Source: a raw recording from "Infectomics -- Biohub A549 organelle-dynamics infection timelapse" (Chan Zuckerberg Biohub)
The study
Live A549 human lung adenocarcinoma cells carrying fluorescent reporters are imaged in 3D over time on Mantis, a combined label-free and light-sheet microscope. With this marker, uninfected control (9 fields, one well) and dengue virus at MOI 5 (45 fields, five wells) were filmed.

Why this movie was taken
It is one dengue field (MOI 5) of a collection on organelle dynamics during infection; nobody chose it for what it shows. Left panel: fluorescence, green = SEC61B (endoplasmic reticulum), magenta = pAL40 (viral infection reporter). The record does not explain pAL40; from general knowledge, flavivirus sensors of this kind are anchored in the ER and move into the nucleus once the viral protease cuts them. Right panel: label-free phase of the same field, one plane. 67 frames, 30 min apart, 3 to 36 h after infection (taking the archive's 'hours post perturbation' as the first frame); 0.227 µm per pixel. Fluorescence is a projection that may not span the cells' whole depth, shown with gamma 0.7 and fixed contrast; the brightest parts can saturate. Bleaching, drift and focus are uncorrected. Fields of one well can overlap.

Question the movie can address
What happens, if anything, to the ER marker, the infection reporter and cell shape over this period, and when, cell by cell?

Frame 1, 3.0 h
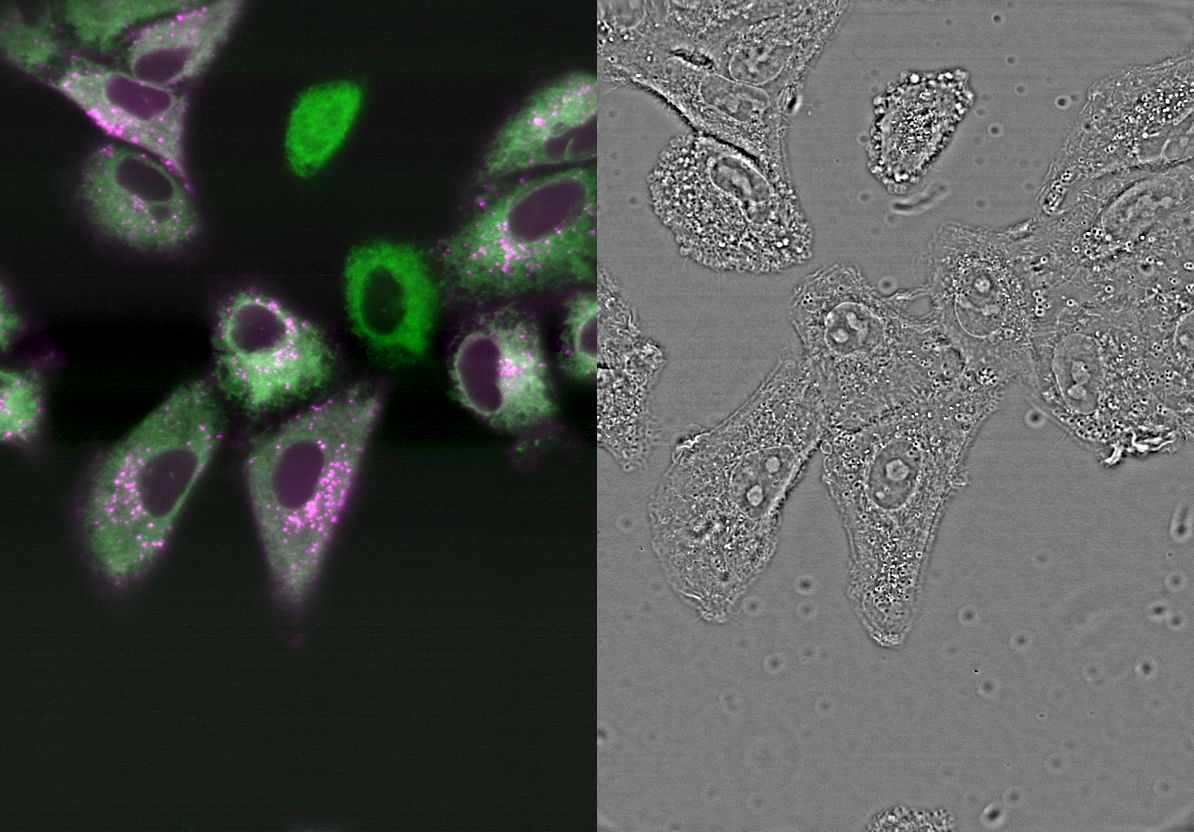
These A549 epithelial cells carry two reporters on the membrane system dengue depends on. SEC61B, a subunit of the translocon that passes new proteins into the ER, outlines a lacy network continuous with the nuclear envelope. From other work, dengue enters by endocytosis, its RNA is translated at the ER into one polyprotein, and its NS2B-NS3 protease helps cut this apart; replication then occurs in pockets of remodelled ER membrane. If pAL40 is an ER-anchored protease sensor, cleavage should send its signal into the nucleus, timing infection in each cell.

At 3 h, the cells show no clear sign of that switch. In most, pAL40 overlaps the ER and leaves the nucleus only dimly filled, a baseline for later comparison. Its bright cytoplasmic puncta are probably reporter in lysosomes or aggregates; so early, they need not be viral. Two cells, one isolated and one in the central cluster, have strong SEC61B but almost no pAL40, so they may be unable to report infection.

Most cells are spread and attached, with distinct nuclei and nucleoli in phase. The isolated cell is compact, granular and knobbly at its edge, and SEC61B shows no clear nuclear gap, so it may already be stressed, whether or not it is infected.

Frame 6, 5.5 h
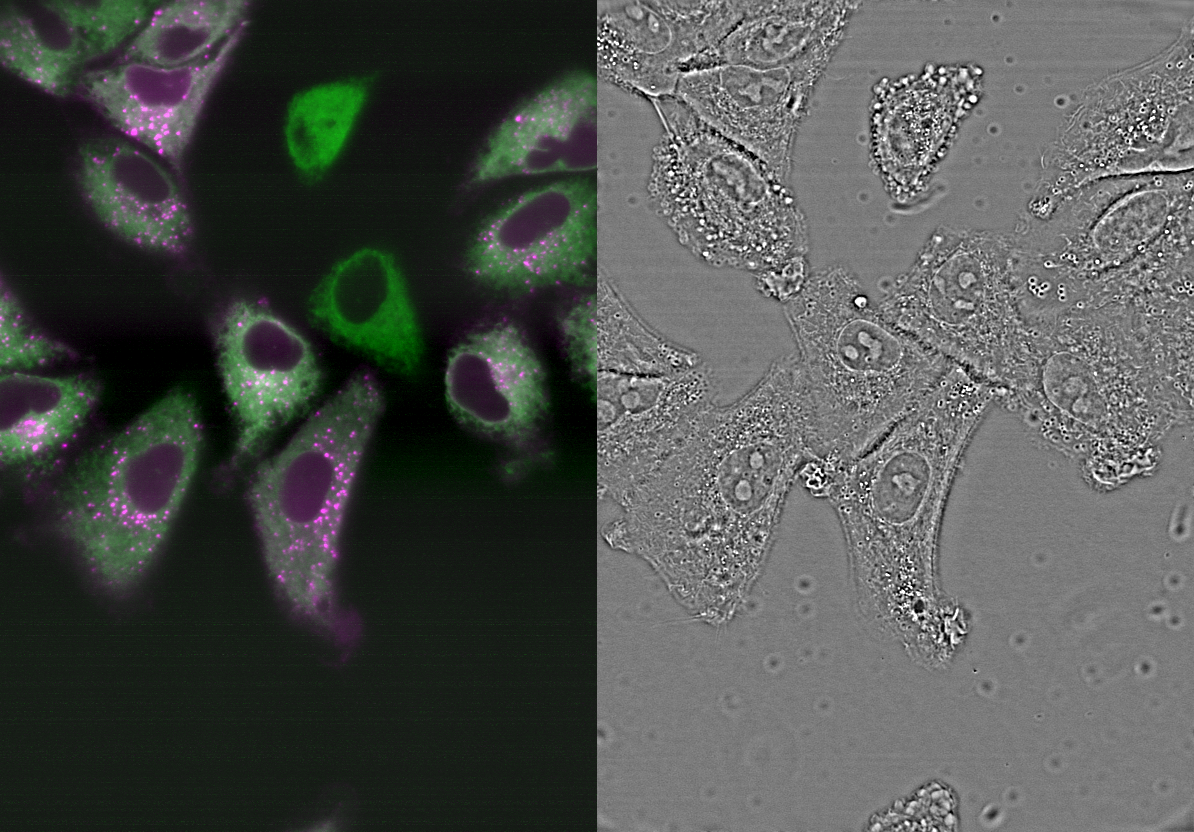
Dengue, if it has entered these cells, has not yet made enough protease to trip the reporter clearly. Through 5.5 h, pAL40 stays with the ER and in puncta, and nearly all nuclei remain at their dim baseline. The exception is the broad cell at the lower left of the cluster, whose nucleus is about 30% brighter at 5.5 h than over the preceding hours; a single frame's rise is not yet a switch. From other work, these hours cover uncoating and the first rounds of translation, so a silent sensor does not mean an uninfected cell. SEC61B likewise keeps its reticular pattern and nuclear rim, with no sustained reorganisation.

The cells are motile. The left-edge cell moves in and meets its neighbour, while the central pAL40-poor cell changes from rounded to angular. Membrane ruffles, probably actin-driven, form and fade at free edges. The lower cell's ruffle carries faint pAL40 with little SEC61B, suggesting some reporter is soluble or at the plasma membrane, which could also explain the nuclear haze.

The isolated cell's edge alternates between smooth and knobbly as it changes shape, and a nuclear gap is now visible, so it is active, and its earlier missing gap was probably due to its thickness rather than ER damage.

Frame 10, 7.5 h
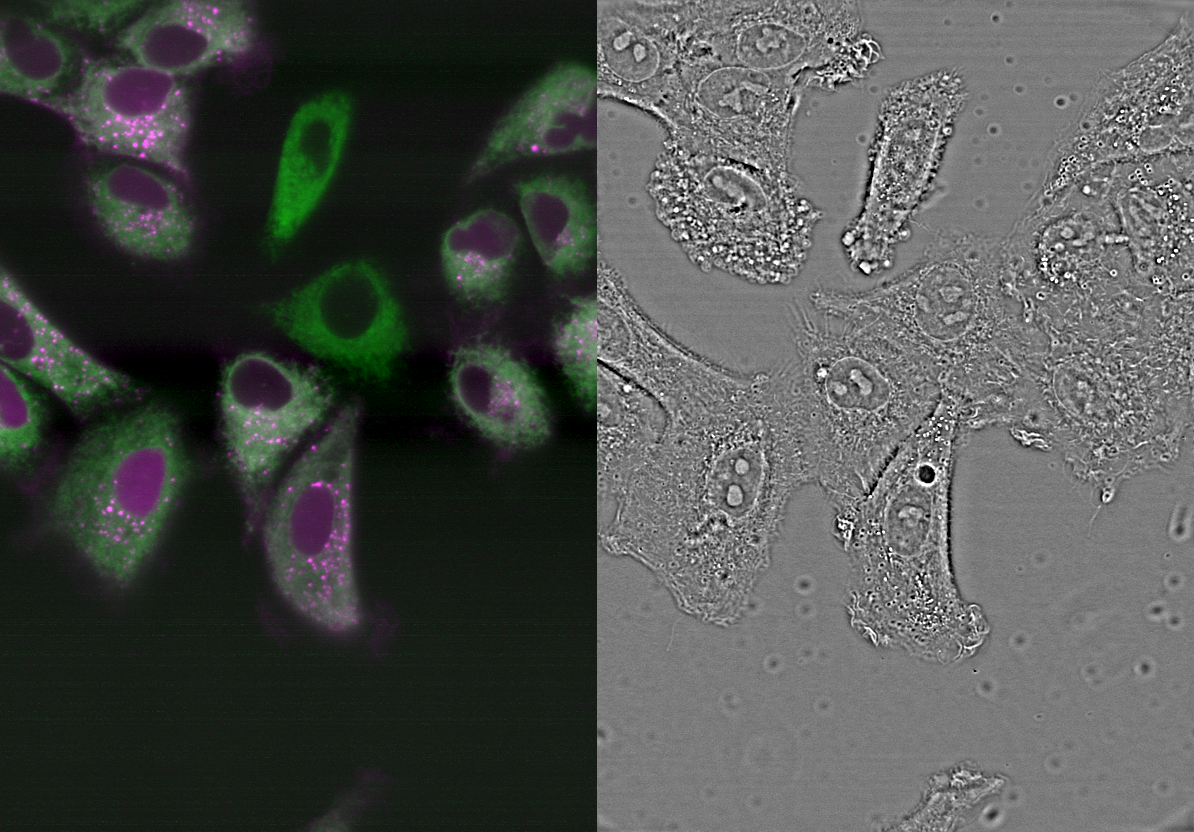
The first cells are tripping the sensor. In the broad cell at the lower left of the cluster, nuclear pAL40 climbs in every frame, from about 1.3 times its early level at 5.5 h to about 2.6 times at 7.5 h, while its cytoplasmic pAL40 falls by nearly half. The nucleus of its neighbour at the field edge more than doubles between 6 and 7.5 h, and the cell below the upper group begins a slower rise, while most others stay dim. If pAL40 works as assumed, viral protease is cutting it from the ER and freeing it to enter the nucleus, with different timing in each cell. In other cells such a sensor first moves about 8 h after dengue infection and not at all in mock-infected cells [PMC9640912]. Both leading cells keep an intact SEC61B pattern and normal nucleoli, so the switch precedes visible ER damage.

A cell in the right-hand group divides. Its nuclear outline is still present at 6 h; by 6.5 h it has rounded and is pinching in two, its ER shared between both lobes, and by 7.5 h the daughters have flattened around re-formed nuclei. Their nuclear pAL40 stays low, although mitosis briefly opens the nucleus to soluble reporter.

The isolated cell stretches into a spindle, still motile.

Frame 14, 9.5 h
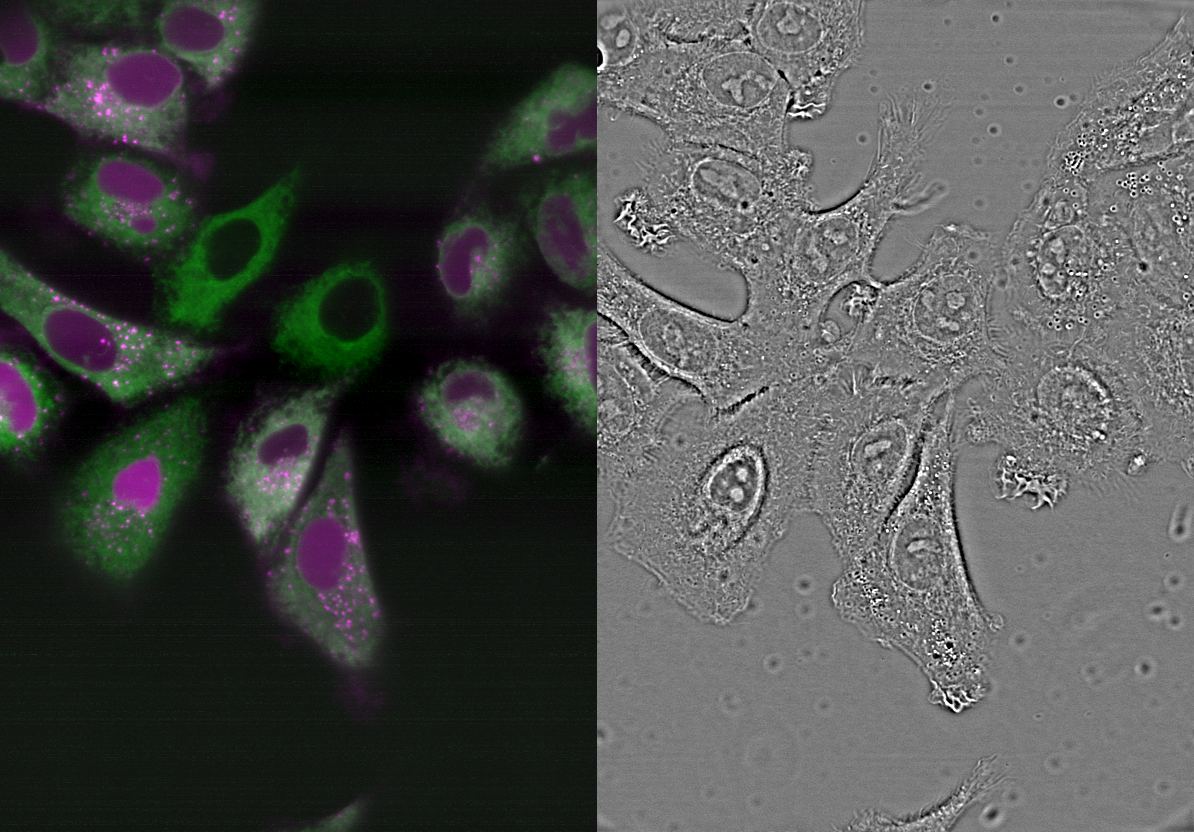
Viral protease is probably still cutting the sensor in the two early cells. In the broad cell at the lower left of the cluster, nuclear pAL40 keeps climbing to 9.5 h, over four times its early level, while its cytoplasm is left mostly with SEC61B and a few puncta, as expected if reporter moves from ER to nucleus; its neighbour at the field edge also stays bright. The broad cell's nucleus becomes smaller and more angular, with a sharper phase outline, but its ER and attachment look intact.

The cell below the upper group follows more slowly: its nuclear pAL40 rises in step after step and has more than doubled by 9.5 h, while its cytoplasmic pAL40 falls and the cell flattens from granular to spread. A small round pAL40 body appears beside its nucleus at 9.5 h, possibly a micronucleus, though one frame cannot settle this. From about 9 h, the lower cell, the punctate cell of the upper group and the right-hand cell start to edge above baseline. The pAL40-rich central cell remains uncut.

The isolated cell migrates into the cluster, spreading and trailing retraction fibres. Its earlier granular, knobbly shape therefore looks reversible, not a sign of dying. Lacking pAL40, it cannot report infection.

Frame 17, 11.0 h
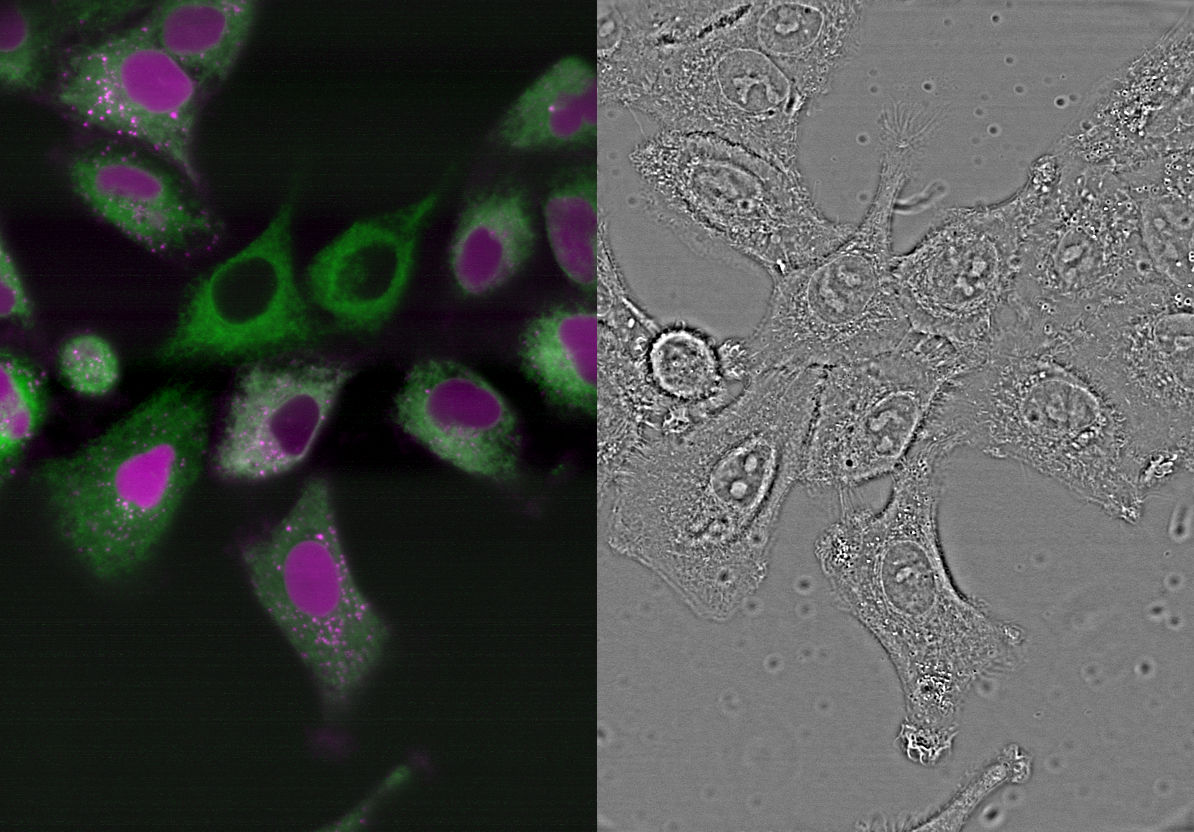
The left-edge cell completes mitosis. Spread at 9.5 h, it rounds up by 10.0 h around a metaphase plate, seen in phase and as a narrow band that SEC61B and pAL40 do not enter. By 10.5 h a smaller round daughter holds a re-formed nucleus. What is probably its sister lies at the field edge, where the parent's long tail ran, and looks spread again, while the round one is still not flattened at 11.0 h. The cell's nuclear pAL40 had risen only slightly beforehand, and its rounding is division, not death.

Protease is probably becoming active in more cells. Nuclear pAL40 rises frame by frame in the lower cell, the punctate cell of the upper group and the right-hand cell, to two to three times baseline by 11.0 h, while their cytoplasmic pAL40 falls. All remain below the broad cell, which stays bright with an intact ER. Flattening is an unlikely cause: cells in uninfected fields filmed alongside spread and divide without filling their nuclei. The central pAL40-rich cell stays uncut.

In the cell below the upper group, nuclear pAL40 steps up once more at 10.0 h and then levels off while its cytoplasm keeps losing reporter, so its switch looks real. Its round body persists to 10.5 h, then blurs away, so a nuclear lobe now seems likelier than a micronucleus.

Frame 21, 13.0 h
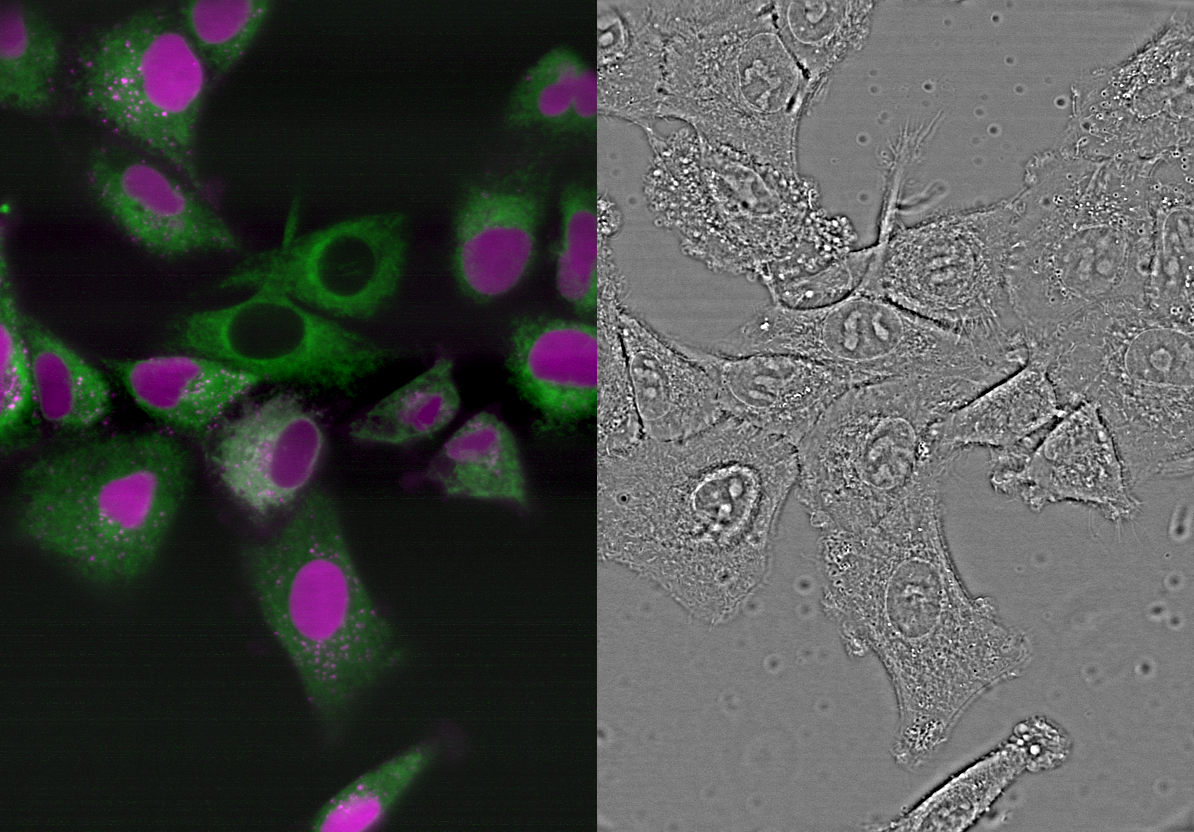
Protease is probably becoming active in more cells. Nuclear pAL40 keeps rising in the lower cell and in the punctate cell of the upper group, and the lower cell's puncta fade as its nucleus fills. The central pAL40-rich cell, the last of the readable cells in the cluster, now starts: its nucleus brightens from 12.0 h, reaching by 13.0 h nearly twice its 11.0 h level, although its cytoplasm still holds as much reporter as before. A cell entering at the bottom edge already has a very bright nucleus, but its onset was not filmed. The broad early cell remains attached and its ER looks intact, but its nucleus stays compact with a heavy phase outline.

Cells still divide. The right-hand cell is spread at 12.0 h, rounded at 12.5 h and two spread daughters with re-formed nuclei by 13.0 h. Before mitosis its nucleus had become brighter than its cytoplasm, about three times baseline, so its sensor was probably already cut; in the new daughters much of the reporter is still in the cytoplasm, as expected just after the nuclear envelope re-forms. The left-edge daughter, round at 11.0 h, flattens by 11.5 h and joins the cluster, completing that division.

Below the upper group, the round pAL40 body reappears at 12.0 to 12.5 h, then seems to merge with the nuclear outline, favouring a lobe.

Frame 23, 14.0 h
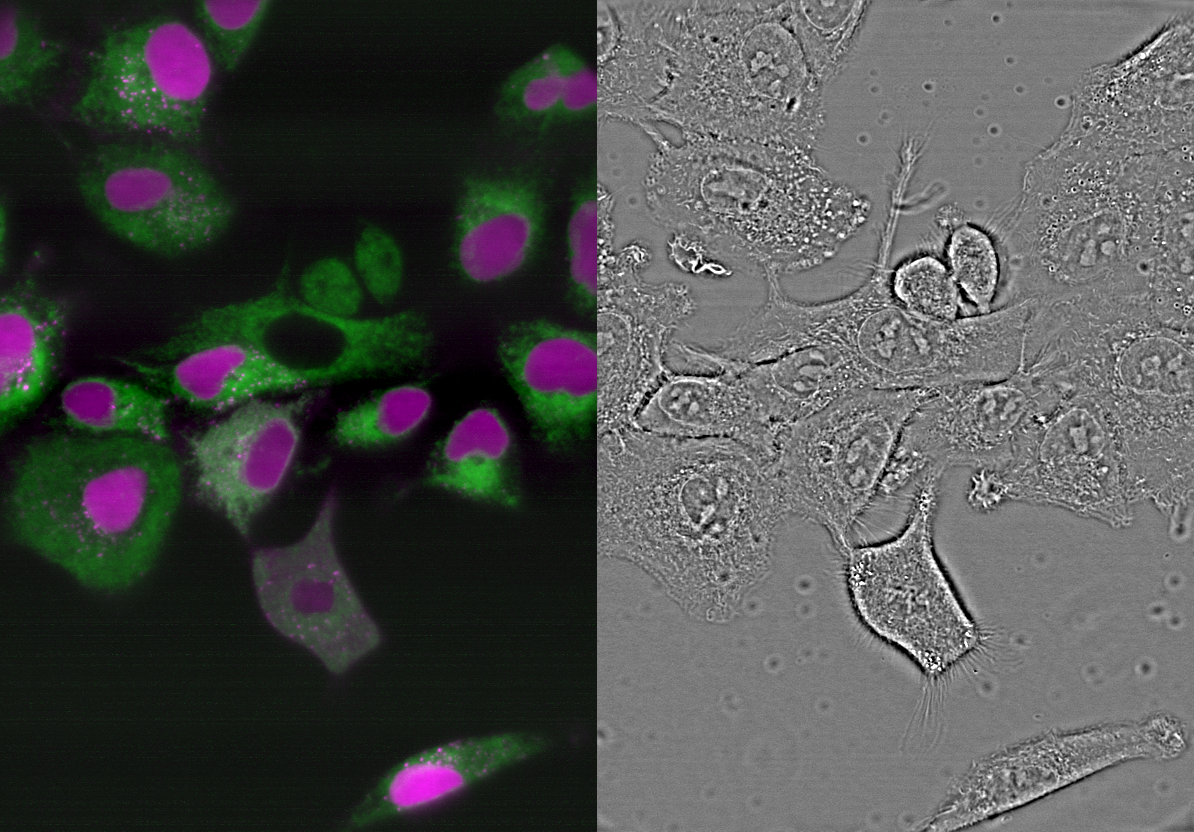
The lower cell enters mitosis even though its sensor has probably been cut. Its nucleus is filled with pAL40 at 13.5 h; by 14.0 h the cell has contracted onto retraction fibres, chromosomes cluster in phase, and pAL40 is spread through the cytoplasm, leaving a small central area that SEC61B does not enter. The nuclear envelope has therefore opened and its pool has escaped, so that pAL40 was largely soluble, as expected of a freed fragment. This drop is not reversal of infection. The right-hand daughters show what should follow: by 13.5 h they have drawn pAL40 out of the cytoplasm into their enlarging nuclei, and both stay bright at 14.0 h.

The central pAL40-rich cell passes a turning point. Its nuclear pAL40 exceeds its cytoplasmic level from 13.5 h, and the cytoplasm starts to lose reporter by 14.0 h, so its sensor too is probably being cut.

One pAL40-poor central cell also divides: it rounds around SEC61B-free chromosomes at 13.5 h and is two compact lobes by 14.0 h. It cannot report infection.

The broad cell's nucleus becomes rounder and loses its heavy outline while staying bright, so its compaction was at least partly reversible.

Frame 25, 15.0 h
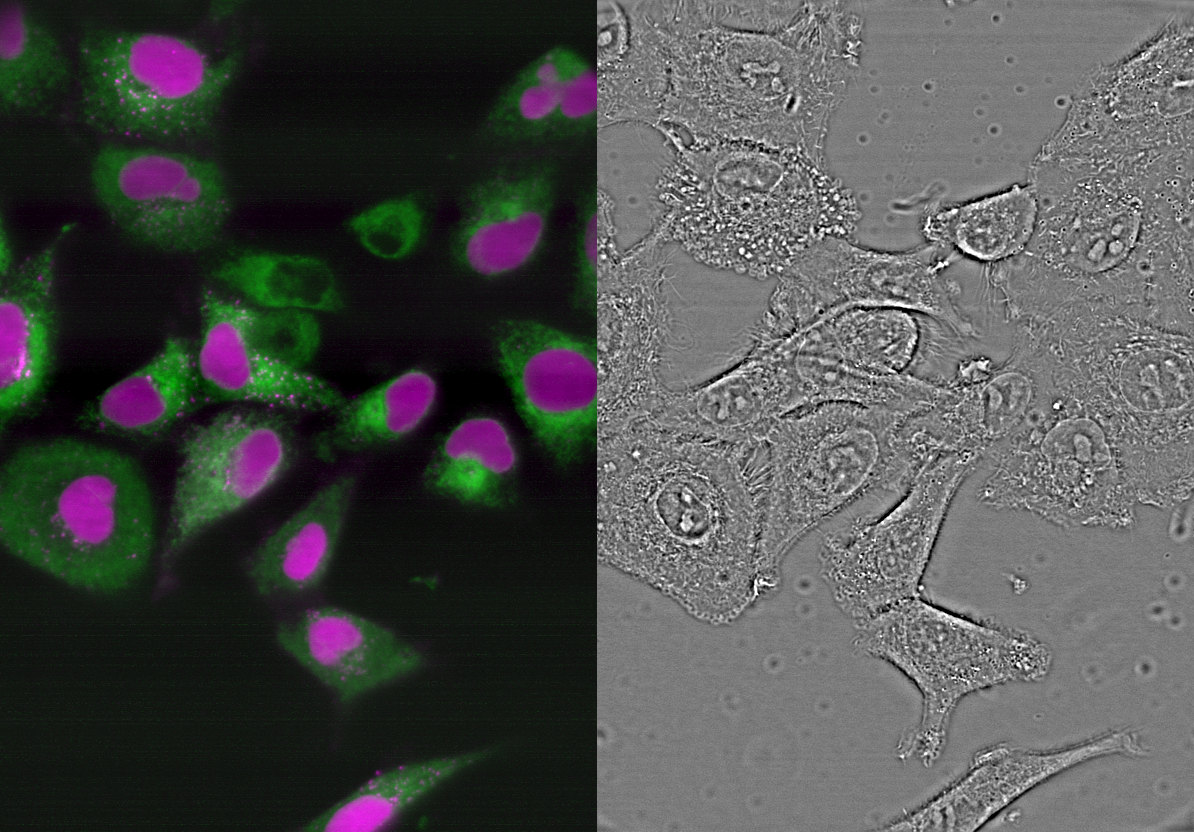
The lower cell completes mitosis, and its daughters pull pAL40 back into their nuclei, which is the re-import expected of a freed fragment with a nuclear-import signal. At 14.5 h the two separated daughters still have pAL40 throughout the cytoplasm, with only faint enrichment in small nuclei; by 15.0 h both nuclei are bright and the flattening cytoplasm holds mainly SEC61B. Import after nuclear envelope reformation thus takes about half an hour. This shows that the pool was mobile and nuclear-targeted, but not that viral protease released it.

The pAL40-poor daughters re-form SEC61B-rimmed nuclei by 14.5 h; by 15.0 h one is a compact cell beside the right-hand group and the other has flattened. The large pAL40-poor cell next to them then changes abruptly. Spread around a big oval nucleus at 14.5 h, it has contracted at 15.0 h into a rounded body, bright-edged in phase, whose SEC61B leaves only a small central gap, so it has probably entered mitosis.

The pAL40-rich central cell is now clearly switching: its nucleus is about three times brighter than its cytoplasm at 15.0 h, and its ER is losing reporter. The broad early cell's nucleus becomes notched and its heavy phase outline returns, so its 14.0 h recovery was only temporary; the cell remains spread.

